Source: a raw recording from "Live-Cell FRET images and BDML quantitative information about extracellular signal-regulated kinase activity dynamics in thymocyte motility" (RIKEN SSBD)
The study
Two-photon imaging of mouse T-lineage cells carrying a nuclear FRET biosensor for ERK (Lck-EKAREV-NLS), in a lymph node, an explanted thymic lobe and thymic slices, to study ERK activity and cell motility.

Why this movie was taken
It is one of several no-inhibitor control recordings of CD8 single-positive thymocytes, collected alongside recordings of cells pretreated with the MEK inhibitor U0126 (made on other dates). Sorted labelled cells were seeded onto a living, unlabelled C57BL/6 thymic slice before imaging. Region: medulla according to the paper and raw file name, but cortex in the archive title. Green is CFP + FRET, magenta red-channel autofluorescence, blue probably collagen second harmonic (channel identities inferred). Labelled cells are few, smooth green discs about 5-7 µm across; white or magenta bodies (dendritic cells according to the paper) and green specks are inferred host autofluorescence. Colour and brightness do not report ERK activity. Single panel, 127 µm wide; 60 frames, about 30.5 s apart, 0 to 30.0 min. Maximum projection of 11 planes 3 µm apart, so depth movement is hidden and cells can enter or leave; tissue and focus drift are uncorrected.

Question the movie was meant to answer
How, if at all, do untreated CD8 single-positive thymocytes move within the thymic slice, for comparison with MEK-inhibited cells?

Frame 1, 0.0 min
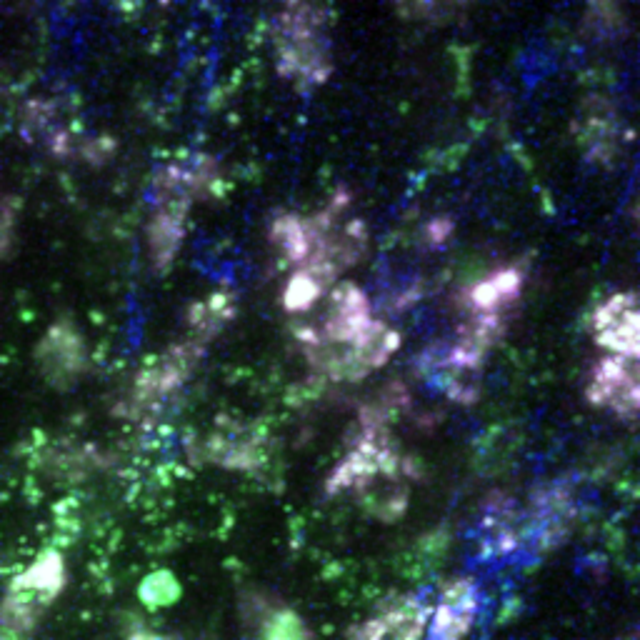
A CD8 single-positive thymocyte has survived positive selection and, in the intact thymus, normally follows CCR7 ligands into the medulla. There it crawls among dendritic and epithelial cells, pausing to sample their self-peptides on MHC class I; strong recognition can delete it. Other work describes medullary thymocytes as fast, often covering around 10 µm per minute. T-cell receptor signalling activates ERK through MEK, so the experiment asks whether that pathway tunes motility; this untreated slice supplies the baseline. Because the biosensor sits in the nucleus, each labelled thymocyte shows only its nucleus, and its thin cytoplasm and trailing uropod go unseen.

At the start, few donor thymocytes can be suspected in this volume, and none is certain. The most conspicuous candidate is a smooth, compact, nearly round body about 7-8 µm across among the speckled host material, but it also glows strongly in the autofluorescence channel, as host granules do, so it may be a host body; another like it lies at the nearby edge of the field. A much fainter smooth patch, pressed against a dense bright host inclusion, gives signal almost only in the biosensor channels, and may be an out-of-focus donor nucleus. Large, granular autofluorescent host cells, probably dendritic cells or macrophages loaded with lysosomal material, fill much of the tissue, with probable collagen strands between them. The dark gaps are likely packed with unlabelled thymocytes. This host landscape resembles medulla, but cannot settle the conflicting region label.

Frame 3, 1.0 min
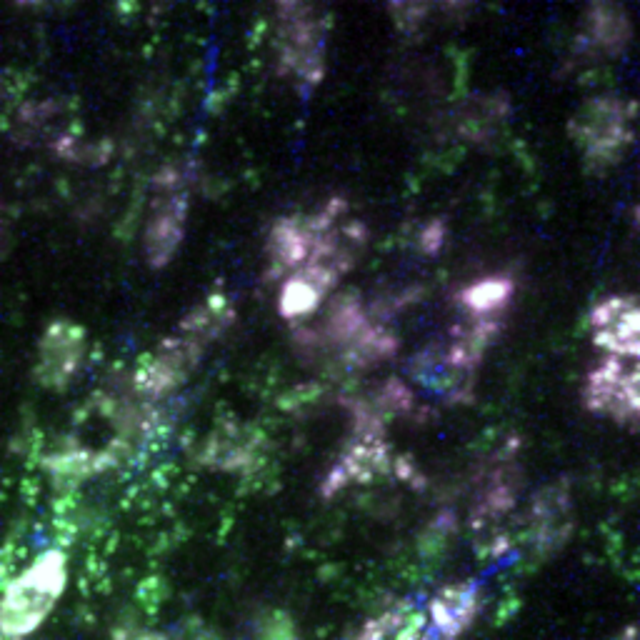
The round candidate is slipping out of the imaged volume in depth rather than crawling across it. It fades over two successive frames to a faint, speckled patch with a sideways shift of about 2 µm, while the field as a whole shifts under 0.5 µm; its fading is uneven, so even that small shift may be a change in which part remains visible. Its glow in the autofluorescence channel fades with it, which keeps a host body as likely as a donor nucleus. The similar body at the nearby edge dims too. The faint smooth patch beside the dense inclusion, the better match for biosensor alone, is gone within 30 s, whether by crawling or by the change in depth.

Stationary host structures change at the same time: collagen signal weakens, the large central host cell fades, and the bright host cell beside the candidate reveals more of its elongated body. This shared change points to the slice settling or the focus drifting, so the losses are weak evidence for active migration, though a crawl in depth could add to them. Nor does the fading indicate death or a drop in ERK activity.

One pale host cell now surrounds a dark pocket of roughly thymocyte size, possibly holding an unlabelled thymocyte; drift may simply have exposed it.

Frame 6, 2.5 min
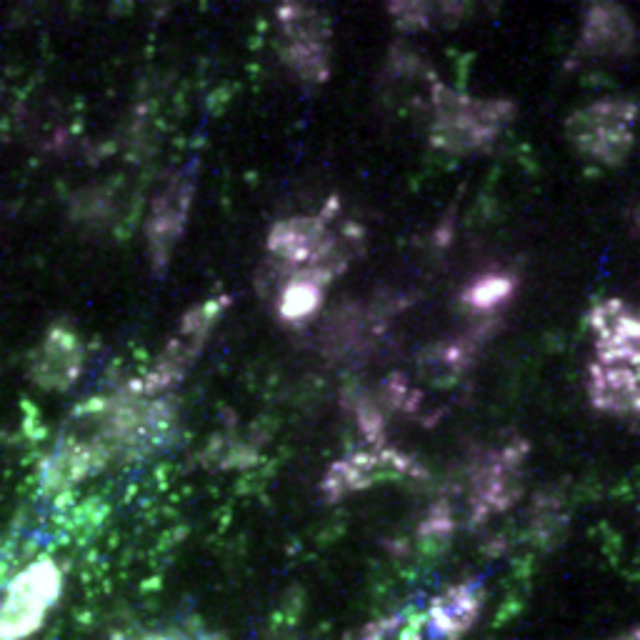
The round candidate is now all but gone: its faint residue beside the bright host cell dwindles to a trace, and no other convincing labelled nucleus enters. For this interval the slice offers no measurable thymocyte track, so it says nothing about whether these cells are fast or arrested.

The host network keeps changing gradually while its cell bodies hold their lateral positions. A branched host cell comes into view, the pale central one fades further, and another reveals a thin process, much as if successive depths were passing through the imaged volume. Continued slice or focus drift explains this more simply than many cells reshaping together.

The dark pocket in the pale host cell narrows steadily and is almost filled by 2.5 min. An unlabelled thymocyte may have slipped out and let the host cytoplasm close in, but drift onto the solid part of the cell would look the same. Lower down, the granular host cell opens into an arch over a dark space, perhaps draped around unlabelled thymocytes, with the same caveat.

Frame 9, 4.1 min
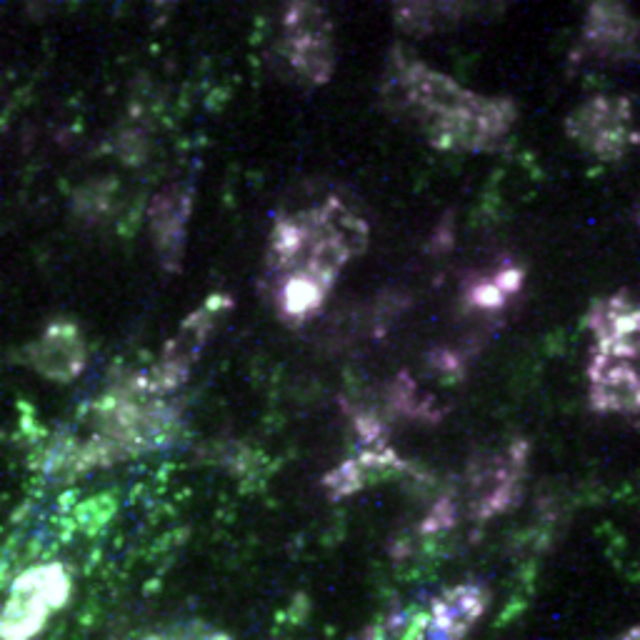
No labelled thymocyte returns to this volume, so the control still yields no motility track. The one compact cell that becomes clearer, in the speckled tissue near the bright cell at the field's edge, gains an outline about 8 µm across, but it is granular with dark gaps. That suits a vesicle-filled host cell better than a smooth sensor-bearing nucleus, and it appears in place rather than crawling in.

Host cells keep their positions while their interiors change. A brightly autofluorescent body slowly resolves into two, about 5 µm apart; these are probably dense lysosomal or phagocytic inclusions in one host cell, perhaps debris from engulfed thymocytes, though no engulfment is seen. The branched host cell now reads as a long curved band, and a slender process opens around a dark gap that might hold an unlabelled thymocyte. Continued drift through depth could produce all of these, with slow organelle movement or cell reshaping possibly adding to them.

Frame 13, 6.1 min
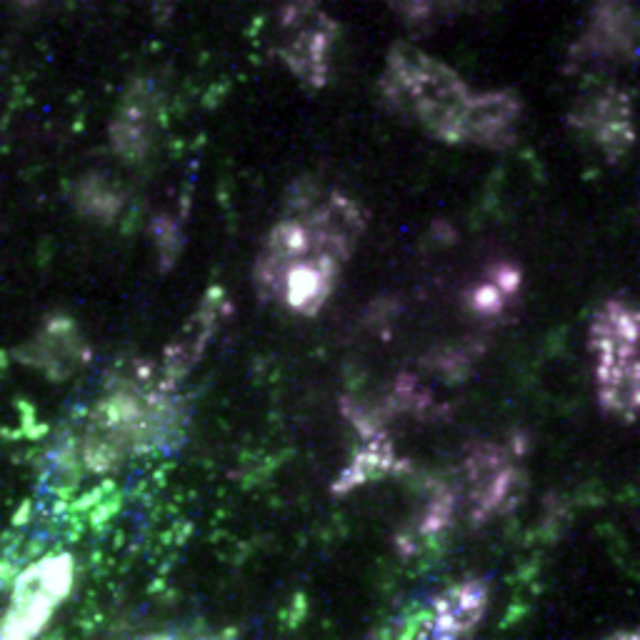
The donor thymocytes remain absent from this volume, so another two minutes pass without a motility track. The granular compact cell considered last time breaks up into an elongated cluster of separate granules without moving off. A sensor-filled nucleus should stay smooth, so this strengthens the reading of vesicle-laden host material.

The host cells stay anchored while their visible parts change. The long curved band gradually divides into an oblong body and a smaller rounded one pressed against it, so it is probably two touching cells, or two lobes of one, rather than a single process. The branched cell's arch loses its long arm and draws into a compact wedge, while a small rounded cell near the collagen becomes angular. Retraction by motile dendritic cells could do this, but so could continued drift in depth. The paired dense inclusions keep their roughly 5 µm spacing, which suggests two stable bodies becoming better resolved rather than one dividing.

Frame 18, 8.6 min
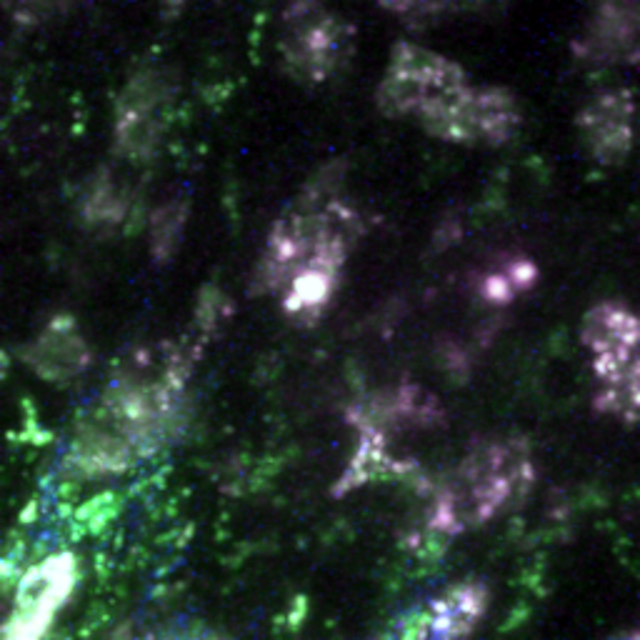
No donor nucleus enters, so thymocyte motility remains unmeasured, but one host cell may now be moving. The paired dense inclusions travel together about 3 µm, away from the large central host cell and mostly after 7.1 min. Neighbouring host cells shift only about 1 µm or wander back and forth, so whole-slice drift does not easily explain it. The spacing stays near 6 µm and a faint haze trails behind, as if a slowly crawling dendritic cell or macrophage carries both inclusions; local tissue slippage could do the same.

The central host cell extends a pale process from the end opposite its brightest inclusion, and a small body becomes distinct beside that inclusion. Slow reshaping and vesicle movement could account for this, as could drift in depth.

The branched cell again shows an arm reaching toward its granular neighbour, so the earlier apparent withdrawal was not a lasting retraction; it was probably a change in what was in view.

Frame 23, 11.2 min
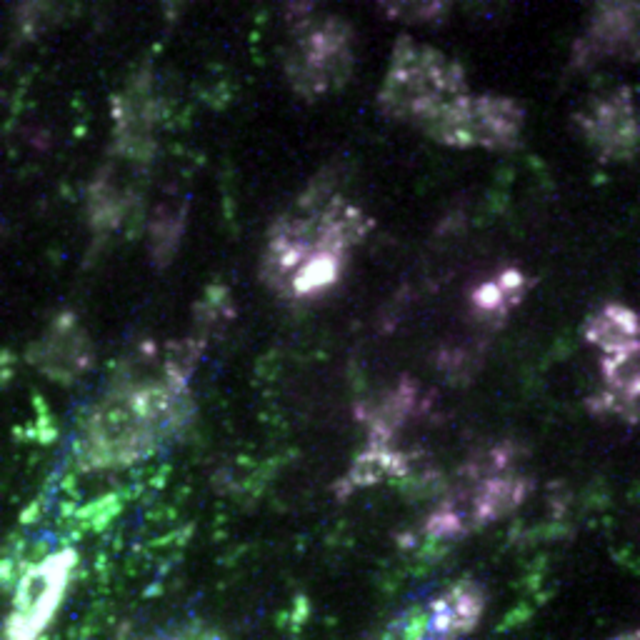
Host cells are rearranging their contents while donor thymocytes stay absent, so the control still has no motility track. Within the large central host cell, the brightest inclusion and a smaller one draw together from about 9 to 6 µm, mostly by 9.7 min, and stay close. They move in opposite directions, so sideways tissue drift cannot explain it; probably cytoskeletal transport of phagolysosomes or reshaping of the cell body does, though a change in depth or tilt could add.

The dense pair turns back about 2 µm toward that cell, which weakens my earlier suggestion of a directed crawl. Its spacing dips to roughly 4 µm before partly reopening, so these are probably separate, mobile inclusions, and finer granules and a thin process now show beside them.

The branched cell loses its arm toward the granular neighbour by about 10 min, and its body opens around small dark gaps. This could be dendritic probing, but the arm has disappeared before and returned, so drift in depth remains possible.

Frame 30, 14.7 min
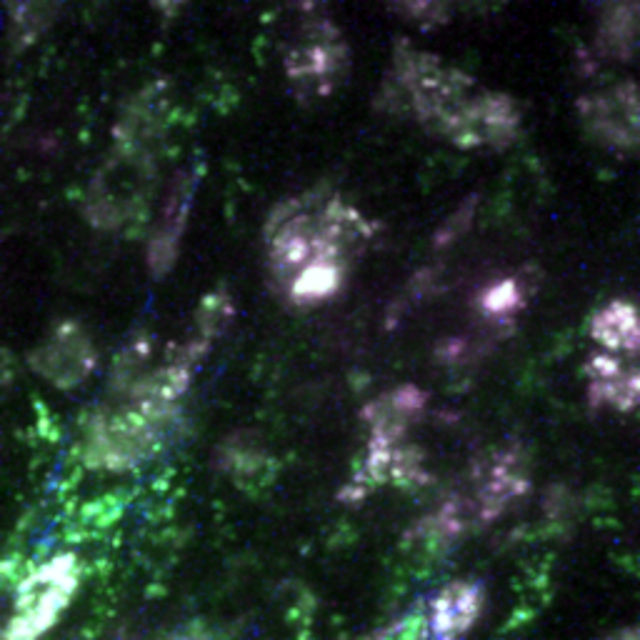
Inside one host cell, the paired dense inclusions close up while donor thymocytes stay absent, so the control still has no motility track. Their spacing falls from roughly 5-6 µm to under 4 µm by 12.2 min. By 13.2 min they form one elongated mass that stays closed but sometimes looks two-lobed. Docking or fusion of phagolysosomes along the cytoskeleton would fit, but one inclusion sliding over the other in depth would look alike in this projection, so fusion is not shown.

The central host cell's two inclusions ease apart only slightly, from about 6 to 7 µm, as its body rounds into fine arcs. Most of the approach I described earlier therefore persists, with small jostling on top.

The curved granular cell at the tissue edge separates into two clusters by 13.2 min, supporting two touching cells. Meanwhile a pale cell opens around a dark pocket and a spindle-shaped neighbour sharpens beside a probable collagen strand; depth drift probably contributes to these changes.

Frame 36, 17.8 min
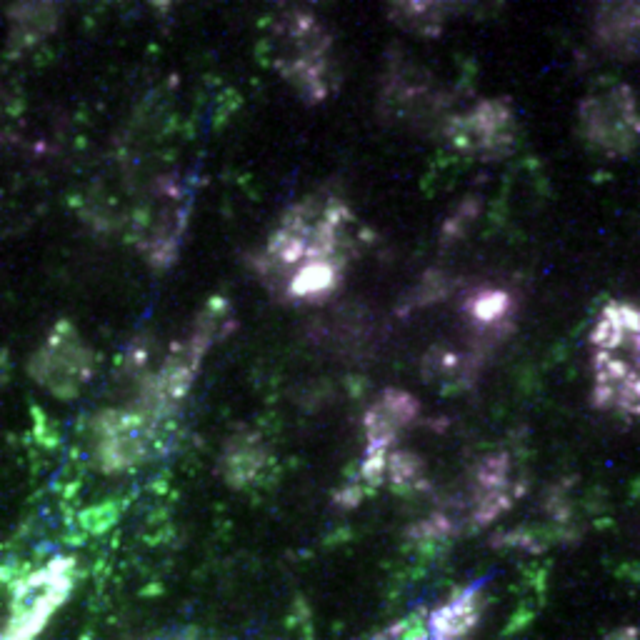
The closed dense mass now shifts through the tissue as one unit, about 4 µm obliquely toward the large central host cell, steadily from 14.7 to 17.8 min. The field as a whole drifts less than 1 µm in a similar direction and the central cell's brightest inclusion also moves less than 1 µm, so whole-slice sideways drift explains only a small part. Probably a dendritic cell or macrophage is slowly crawling or repositioning its phagolysosomes, though local slippage remains possible. A faint body beside the mass becomes clearer, as does a pale rounded profile with one small inclusion; they may be two parts of one cell or two neighbours.

The central cell's two inclusions stay about 6-7 µm apart while its fine arcs give way to granules. One half of the elongated host pair fades and the ring around the dark pocket dissolves, again fitting depth drift. The edge cell's two granular clusters partly rejoin into a curve, which weakens my case for two touching cells.

No donor nucleus enters, so the control still yields no motility track.

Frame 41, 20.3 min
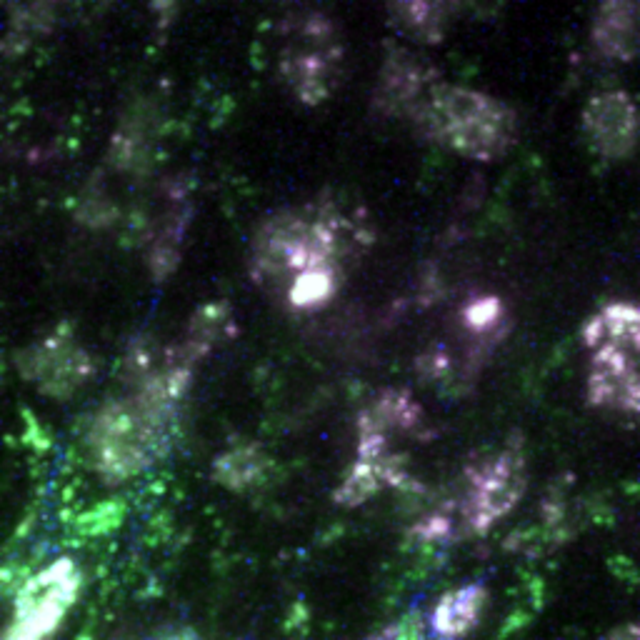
Host cells here are either spreading or being exposed at a new depth. The granular cell toward the upper edge grows from a compact body into an oblong, mesh-like one about 17 µm long by 19.3 min, against a fainter neighbour. The granular cell below the dense mass fills out too, and extends toward the tissue between them. Dendritic cells could spread this way, but probable collagen fades over the same minutes beside a host cell that shows a hollow interior, so depth drift probably explains much of it.

The dense mass and the central cell's brightest inclusion both shift about 2 µm in roughly the same direction, so this step is probably mostly local tissue drift and does not extend the earlier independent movement. The mass stays closed at the head of an elongated pale body, while the rounded profile remains separate across a dark gap, favouring two neighbouring cells.

No convincing donor nucleus appears, so thymocyte motility remains unmeasured.

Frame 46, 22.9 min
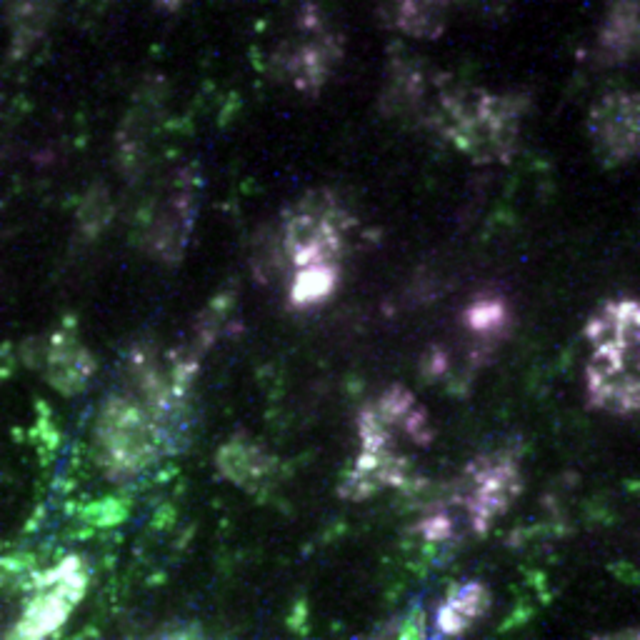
The host phagocyte's dense mass now resolves again into two lobes about 3 µm apart, clearest around 22.4 min and less distinct at 22.9 min. This weakens the fusion reading: the inclusions are more likely two phagolysosomes that docked or overlapped in depth while keeping separate contents. The pale body behind them fades over the same minutes.

The central host cell loses the haze on one flank and shows a narrower, granular body around a small dark pocket, while its two inclusions stay about 6 µm apart. The branched cell's upper part curls into an arch over a dark gap, and the small granular cell near the collagen takes on a more oblong outline. Probing by dendritic cells could contribute, but the mesh-like cell near the upper edge also loses its crisp outline, so its earlier apparent spreading was probably mostly exposure by depth drift.

No smooth donor nucleus appears, so thymocyte motility remains unmeasured here.

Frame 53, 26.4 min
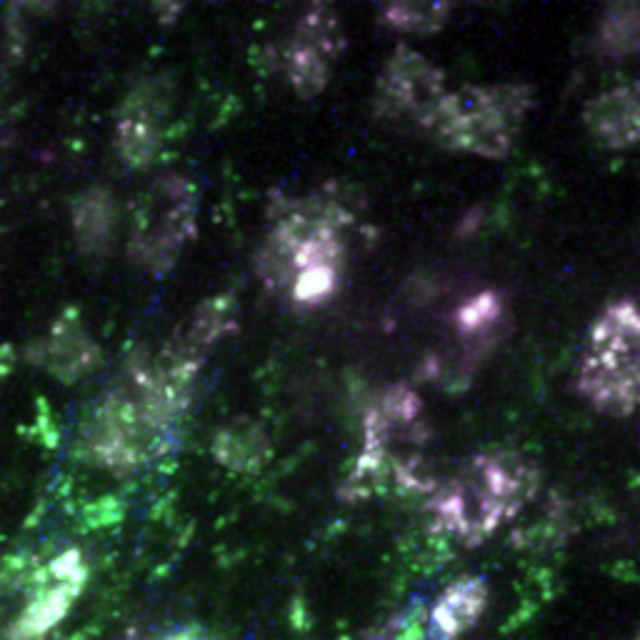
A donor thymocyte probably crosses the volume here, giving this control its one glimpse of migration. At 23.9 min a smooth body about 6 by 3 µm, with signal only in the biosensor channels, lies beside the bright host cell at the collagen. At 24.4 min it is about 9 µm away in the dark gap, shorter and rounder, and at 24.9 min a fainter remnant lies some 6-7 µm farther on, toward the branched cell; by 25.4 min it cannot be followed. That is roughly 15 µm per minute along a nearly straight path, while the field shifts under 0.5 µm, so this is crawling rather than drift. The early elongation suggests a nucleus squeezing through packed tissue, and the fading suggests it left in depth. A gap that looked empty was evidently passable, and probably filled with unlabelled thymocytes. With only three positions, this is a brief speed, not a typical one.

Host cells change far more slowly. In the granular cell beside the branched cell, a bright inclusion drifts inward about 4-5 µm over the whole interval, and by 25.4 min a granular bridge joins it to the main body around a dark pocket, through reshaping or depth drift. The dense pair merges into one outline at 23.9 min, then separates again by 25.4 min, further evidence against fusion. Its pale body reappears and reaches the rounded profile, so my earlier preference for two neighbouring cells now looks weaker than one elongated cell.

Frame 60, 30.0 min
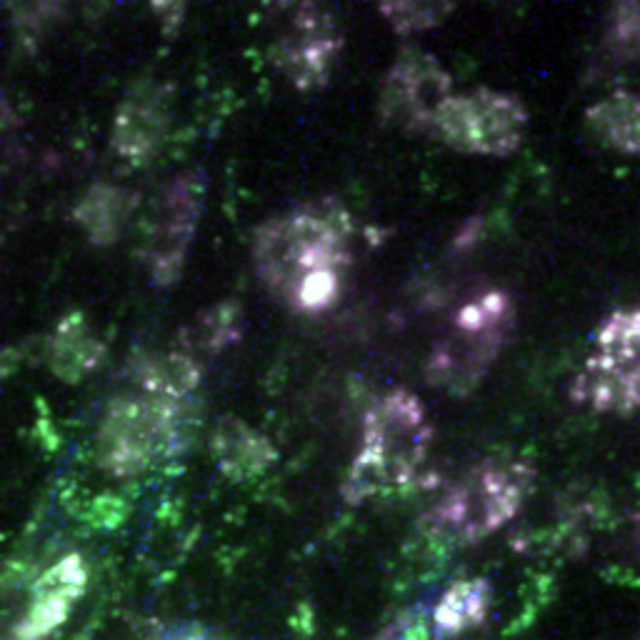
A host phagocyte now shows its two dense inclusions as separate round bodies about 5 µm apart, already distinct at 26.9 min and still so at 30.0 min. They had not fused, and probably remained distinct phagolysosomes throughout. The pale body fills in to join the formerly separate rounded profile in one oval outline, strengthening the case for a single cell.

The branched cell closes into a ring around a dark gap, while the granular bridge to its neighbour thins by 29.0 min. That weakens the reading of lasting gathering there. The ring could be a dendritic cell wrapping an unlabelled thymocyte, but none is visible. Near the collagen, an elongated host strand resolves into a body, a small ring and a separate cluster, probably overlapping cells exposed by depth drift.

No convincing donor nucleus is seen in these last minutes, so the thymocyte that crossed the gap near 24 min leaves the control with one three-position path of about one minute. It shows that a probable untreated donor cell could crawl fast here, but leaves typical speed, pausing and the MEK comparison to other recordings.

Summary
Medullary CD8 single-positive thymocytes normally crawl among host antigen-presenting cells, sampling self-peptides. T-cell receptor signalling can activate ERK through MEK, and the experiment asks whether that pathway tunes their motility. At 0.0 min a smooth, round body looked like a donor nucleus, but it also glowed in the autofluorescence channel as host granules do; it faded by 1.0 min and was nearly gone by 2.5 min as the slice settled. The best donor candidate came later: from 23.9 to 24.9 min a smooth body with biosensor-channel signal alone crossed a dark gap between host cells, covering about 15 µm in one minute before it was lost.

Otherwise the host network filled the view, probably dendritic cells or macrophages. Their bodies stayed largely anchored for 30 min while processes, rings and gaps appeared and vanished, much of it probably through depth drift. One phagocyte's paired dense inclusions closed together by 13.2 min, moved as a unit from about 15 to 18 min, and partly separated around 22 min. They merged again in outline at 23.9 min, separated by 25.4 min, and stood about 5 µm apart from 26.9 to 30.0 min.

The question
This movie answers the question only in part. One probable untreated thymocyte was seen crawling: at 23.9, 24.4 and 24.9 min it advanced about 9 µm and then some 6-7 µm, roughly 12-18 µm per minute on a nearly straight line, while the field moved under 0.5 µm. It was elongated at first, then rounder and fainter, and could not be followed at 25.4 min. So an untreated cell can probably move fast in this slice, but three positions from one cell give no typical speed, turning or arrest time. The early round body is not usable: its identity is doubtful and its fading fits depth drift. The frames at 4.1, 11.2, 20.3 and 30.0 min contain no convincing labelled nucleus, which does not show that donor cells in the slice were immobile. One untreated recording also cannot show a MEK effect, and host-cell movement cannot stand in for thymocyte motility.

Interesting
1. The crossing thymocyte was visible in only three frames. A cell this fast crosses the volume between snapshots, so 30 s sampling of a dim label could miss the most motile cells and favour slow ones. I am fairly confident of the movement, less so that the third, faint position is the same nucleus. Imaging every 5-10 s with a brighter cell-body label would test this.

2. Two dense inclusions in one host phagocyte repeatedly touched and separated. They may be phagolysosomes that dock without fusing. I am fairly confident they remained distinct, but less sure they truly touched, because the projection hides depth. That pair also ended about 5 µm closer to the central host cell's bright inclusion than it began, through slow crawling, organelle transport or uneven tissue deformation. Lysosomal and membrane labels with fast, fine z-stacks registered to collagen would separate these.

3. Host cells often framed dark, cell-sized spaces, including the ring at 30.0 min. These could be wrapped unlabelled thymocytes, perhaps during contact or engulfment, or simply the host cells' own non-autofluorescent nuclei. My confidence in thymocyte wrapping is low. Labelling all thymocytes, host membranes and nuclei, with an apoptosis marker, would distinguish them.

